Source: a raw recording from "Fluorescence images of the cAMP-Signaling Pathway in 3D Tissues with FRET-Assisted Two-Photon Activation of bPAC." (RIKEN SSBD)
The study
2pabPAC joins the light-activated adenylyl cyclase bPAC to mTFP1, which absorbs two-photon light and passes the energy on by FRET, so that cAMP production can be aimed at chosen cells in 3D tissue. PKA activity is read with the FRET sensor Booster-PKA in MDCK cysts and mouse liver.

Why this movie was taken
It is one of several control recordings of live MDCK (dog kidney) cysts with the sensor but no 2pabPAC. Two-photon imaging at 1040 nm; mean of 5 central z planes 2 µm apart, 0.166 µm/pixel. Left: sensor brightness. Right: smoothed acceptor/donor ratio (channel identity inferred) over the baseline median, blue 0.80 through cyan, green and yellow to red 1.35 or more; higher means more PKA activity. Frames are 20 s apart within runs: 5 baseline (0-80 s), 20 after local two-photon stimulation (127-507 s), 10 after whole-field one-photon light, inferred blue (546-726 s). One black frame marks each pause, when light was presumably given; exact times, doses and targets are unknown. No motion or bleaching correction, so bleaching can shift the ratio slowly.

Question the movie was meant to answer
What does the PKA sensor ratio do, where and when, under these light treatments in a cyst without 2pabPAC?

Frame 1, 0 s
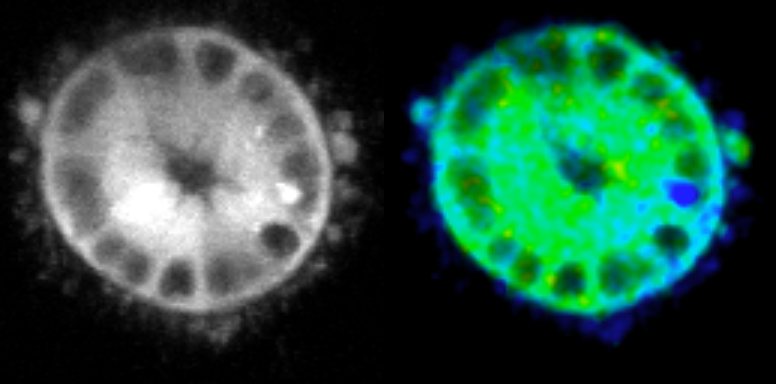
This MDCK cyst is a hollow ball of polarised kidney epithelium. Its wedge-shaped cells rest their bases on the outer rim and point their apical ends at a small, sensor-poor central space, the lumen. The nuclei sit basally as dark ovals, because the sensor is largely kept in the cytoplasm, as expected if "NES" in the file name means a nuclear export signal. Cytoplasmic brightness differs between neighbours, most likely from uneven sensor expression.

In these cells, adenylyl cyclases make cAMP, which frees PKA's catalytic subunits; phosphodiesterases and phosphatases oppose them. PKA phosphorylates Booster-PKA, and the sensor folds and raises its FRET ratio. Without 2pabPAC, light has no introduced cyclase to drive, so the experiment asks whether light alone changes PKA activity or the readout.

The cyst is now at rest. The ratio lies within several percent of baseline in most of the cytoplasm, and the brightest cells are not the highest, so expression level does not set it alone. Small standing differences already exist: the cells beside a very bright body read slightly low, and those between the lumen and the nuclei above that body slightly high. They could reflect different basal PKA activity. The finer mottling, including warmer specks over dim nuclei, is probably noise where signal is weak. The bright body itself, compact and next to a nucleus, reads far below the rest; it is probably autofluorescent or aggregated material, perhaps lysosomal, rather than a pocket of low PKA activity.

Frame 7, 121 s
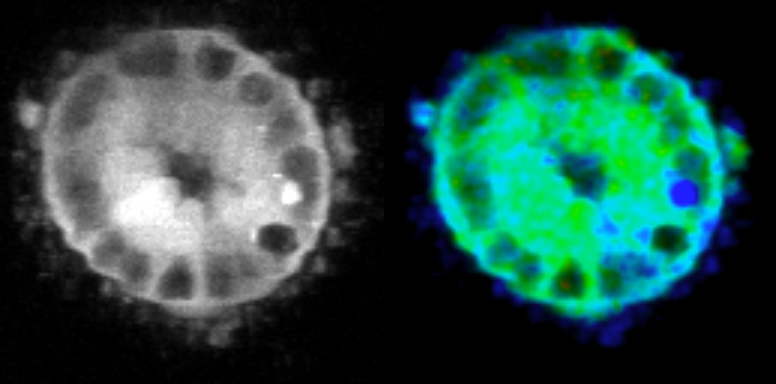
The cyst shows no PKA activation in this first frame after the two-photon pause. No cell or group of neighbours jumps above its earlier level, as expected if light has no introduced cyclase to drive. The frame is already informative: in sister cysts that carry 2pabPAC, the responding cells stand about 0.2 higher in ratio in this same first frame, and are already declining in the next. A slower native response is still possible.

The ratio instead slips slightly across most of the epithelium. This began during baseline, at about 0.004 per frame, so bleaching or a gentle fall in resting PKA activity is likelier than a light effect.

The cells beside the bright body have read lower than their neighbours in every frame, by about 0.07, with a fairly clear edge along a radial cell border. They may have lower basal PKA activity, or some autofluorescence may be mixed in. The body itself stays fixed and low, which still suggests non-sensor material.

The basal outline, smooth before the pause, now looks scalloped. Specks are also smeared sideways, so movement during scanning is likelier than contraction of the cells.

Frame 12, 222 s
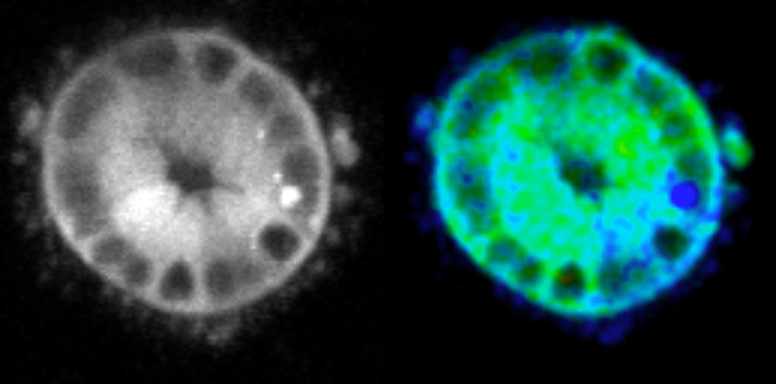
The cyst still shows no PKA activation about 100 s after the first post-stimulation frame. No cell rises and holds, and no higher ratio spreads to neighbours; warmer specks over the dim nuclei come and go between frames, as noise would. In sister cysts carrying 2pabPAC, the responding cells peak in the first frame after this pause and have lost much of their rise by now, so a response of that kind did not occur here. MDCK cells can also activate PKA in their neighbours natively, by releasing prostaglandin E2 after a calcium transient [PMC11496778], but no such radial spread appears.

The epithelium instead keeps slipping gently toward lower ratio, without a step. Its brightness is now about 11% below the start, which favours bleaching, although a slow fall in resting PKA activity could add to it. The cells between the lumen and the nuclei above the bright body slip least. The cells near the body remain lowest, and their radial border with the higher neighbours persists, so this difference belongs to individual cells and predates the light.

The basal outline was smooth again one frame after the pause frame, supporting scan movement over contraction. The fine clefts between the apical ends around the lumen, present since baseline, keep their places, so the epithelium looks undisturbed.

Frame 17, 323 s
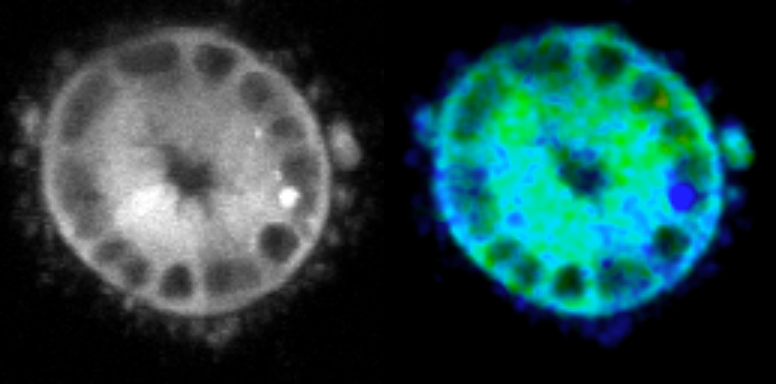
The cyst still shows no PKA activation, now more than three minutes into the run after two-photon stimulation. The cells between the lumen and the nuclei just above the bright body stay slightly higher than their neighbours. They were already so at baseline, and they ease down rather than climb, so this looks like standing variation between cells, not a late response.

The slow slip continues across most of the epithelium, without a step. By 323 s many cells on the far side of the lumen read nearly as low as those beside the bright body. The ratio difference across the radial border has narrowed from about 0.07 at baseline to about 0.05, because the higher cells lose ratio faster than the low ones. Cells on both sides have dimmed by similar amounts, so unequal bleaching is not the obvious cause. Autofluorescence diluting the sensor in the low cells, or real convergence in basal PKA activity, could narrow the gap; the ratio alone cannot separate them.

The small bright granule touching the body also reads low in several frames, supporting shared non-sensor material, perhaps lysosomal. The lumen and nuclei keep their arrangement, so the epithelium appears intact.

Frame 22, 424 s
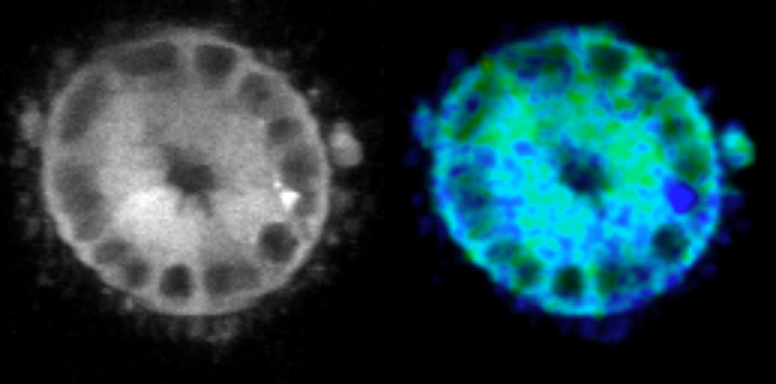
The cyst still shows no PKA activation, now about five minutes into the run after two-photon stimulation. One spot beside the lumen reads higher at 403 s but has faded by 424 s, so it is probably noise at the lumen's weak-signal edge. The slightly higher cells around it keep their lead to 403 s, then read lower at 424 s without having climbed above their starting level.

The epithelium goes on losing ratio slowly and without a step, including cells on both sides of the lumen. A drift shared this widely still fits bleaching best, with falling basal PKA activity not excluded. Brightness is now about 20% below the start.

The radial border between higher and lower cells remains readable but keeps fading, to a difference of about 0.04 on average from 323 to 403 s. It starts near a cleft between apical ends below the lumen, supporting a difference between whole cells rather than a gradient within one. The basal outline scallops once more at 343 s with no matching change in PKA signal, again as expected from movement during scanning.

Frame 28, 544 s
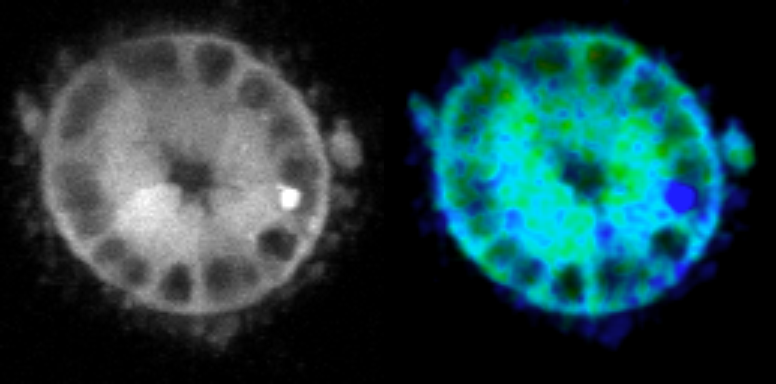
The cyst finishes the two-photon run without PKA activation. From 424 to 504 s its ratio is almost flat at a reduced level, about 0.07 below baseline, and the standing lead of the cells between the lumen and the nuclei above the bright body neither grows nor spreads.

At 544 s, the first frame after the presumed whole-field light, the ratio is slightly higher in much of the epithelium, reversing the usual drift. The rise is about 0.015, several times the frame-to-frame scatter of the whole-cyst value but tiny beside the roughly 0.25 jump seen at this moment in sister cysts carrying 2pabPAC. It is shared by cells all around the lumen, and the low cells near the body stay lowest across their radial border. In three other cysts without 2pabPAC the same step is 0.007 or less, so it is not a reliable effect of the light. An optical effect of the light on the sensor's fluorophores is probably likelier than new cAMP. Recovery in the dark alone is less likely, because the first pause was equally long and brought no such rise. A weak native response remains possible.

Small bright granules appear and disappear near the body, and the one beside it is no longer separate at 544 s. They may be vesicles moving through or out of the imaged planes, which would fit lysosomal material.

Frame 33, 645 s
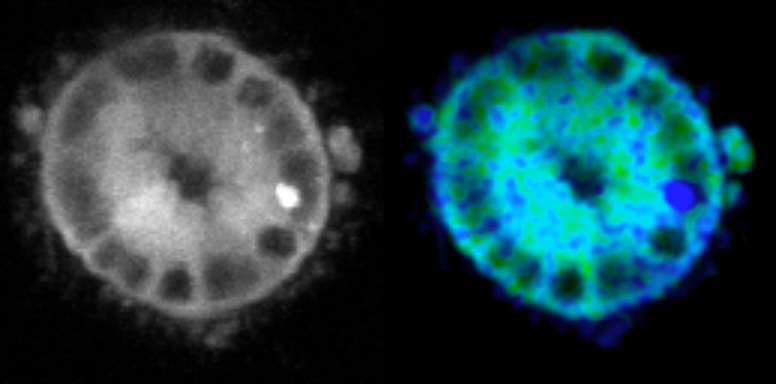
The cyst shows no sustained build-up of PKA activity in the roughly 100 s after the presumed whole-field light. The small, shared rise seen at 544 s does not grow. The ratio instead slides at about 0.002 per frame, within the range of drift seen before the light, so by 645 s it is only slightly above its 504 s level. The early offset followed by resumed drift fits a small change in the fluorophores.

Timing alone cannot exclude a brief native cAMP response: in sister cysts carrying 2pabPAC, PKA activity is also highest in the first frame after this light and takes about 100 s to fall by half. Size is the better argument, since that response is more than fifteen times larger and fills the whole epithelium.

The cells between the lumen and the nuclei above the bright body keep much of their modest lead to 605 s, then ease down, so no cell responds on its own.

The granule beside the bright body is distinguishable again from 565 s. By 645 s it merges with the body's elongated outline, consistent with small movements of clustered, perhaps lysosomal, material.

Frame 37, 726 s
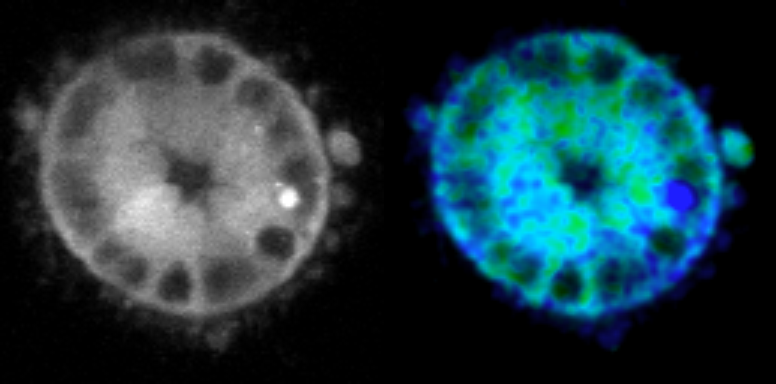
The cyst ends the recording without PKA activation, about three minutes after the presumed whole-field light. Its ratio slides by less than 0.01 from 645 s. Patches that read higher at 726 s, above and below the lumen and toward the bright body, are small and stay within the range these cells have shown since the light, so they are probably noise. The border below the lumen between higher and lower cells is still readable at less than half its baseline contrast, so this standing difference outlasts both light treatments.

Small granules behave like the bright body. One near the nucleus below the body reads low at 686 s, and another beside the upper nuclei reads low at 706 s. Several separate granules sharing this signature strengthens the case for autofluorescent, perhaps lysosomal, material.

Overall, neither treatment produced a lasting PKA response in this cyst without 2pabPAC. The slow decline fits bleaching best: brightness ends near 71% of its start, and among sister cysts without 2pabPAC, those that dim more also lose more ratio. Falling basal activity is still possible. No stimulus here raised cAMP for certain, so the movie alone cannot show how responsive these cells and sensor were, although sister cysts with 2pabPAC show that the sensor can report a strong rise under the same protocol.

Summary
This MDCK cyst is a single layer of polarised kidney cells around a small lumen. In its cytoplasm, the balance of adenylyl cyclases and phosphodiesterases sets cAMP, which frees PKA to phosphorylate Booster-PKA; phosphatases reverse this. Without 2pabPAC, light has no introduced cyclase to drive.

At rest (0-80 s), the ratio lay near baseline, with small standing differences between cells, and began to slip. After local two-photon stimulation, no cell or group of neighbours rose and held its level. The ratio instead sank gradually across the epithelium, to about 0.07 below baseline by 424 s, then was almost flat to 504 s. Brightness fell too, to about 71% of its start by the end. Sister cysts without 2pabPAC that dimmed more also lost more ratio, so bleaching is the likelier cause, with falling basal PKA activity possible. After the presumed whole-field light, the ratio was about 0.015 higher around the lumen at 544 s, then resumed its slow slide. Lumen, nuclei and outline persisted, so the epithelium appeared intact.

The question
Neither light treatment produced a sustained rise in the PKA sensor ratio. The two-photon run (121-504 s) shows only a slow, shared decline, without a local focus or spread. Under the same protocol, responding cells in two sister cysts with 2pabPAC rose by about 0.2 in the first frame after two-photon light, and the whole epithelium by about 0.25 after whole-field light, halving in about 100 s. The widespread step here is more than fifteen times smaller, and it was 0.007 or less in three other cysts without 2pabPAC. A light effect on the fluorophores probably explains it. A brief native cAMP response is not excluded, because a true PKA response also peaks in the first frame.

The movie answers clearly for responses of the 2pabPAC kind and partly for small or short ones. Drift, noise, the pauses and the unknown target limit sensitivity. The sister cysts show that the sensor can respond, but no stimulus of known effect, such as forskolin, tests this particular cyst.

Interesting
1. Cells beside the bright body read lower than their neighbours across a radial border below the lumen, from baseline to 726 s. The difference shrinks from about 0.07 to 0.03, although both sides dim equally. Basal PKA activity may differ between cells, or autofluorescence may lower the ratio. The difference is fairly sure, its cause uncertain. Compare a phosphorylation-dead sensor and PKA inhibition (H-89), then forskolin.

2. The bright body and several small granules read very low, and the small ones come and go. Similar bright, low-ratio bodies occur in sister cysts, and in those with 2pabPAC they stay well below the cytoplasm when PKA is activated, so they probably do not report PKA normally. They may be lysosomes holding autofluorescent material or partly degraded sensor. Confidence is moderate. Test with LysoTracker, spectral imaging and cysts lacking sensor.

3. A rounded body just outside the basal surface carries signal but shares little of the decline: its ratio starts about 0.03 below the cyst median and ends about 0.02 above it, and it barely dims until late. It could be a shed fragment, a bleb or a neighbouring cell, perhaps with different PKA activity or bleaching. Confidence is low, because its signal is weak. Test with a membrane dye, a viability dye and full z stacks.

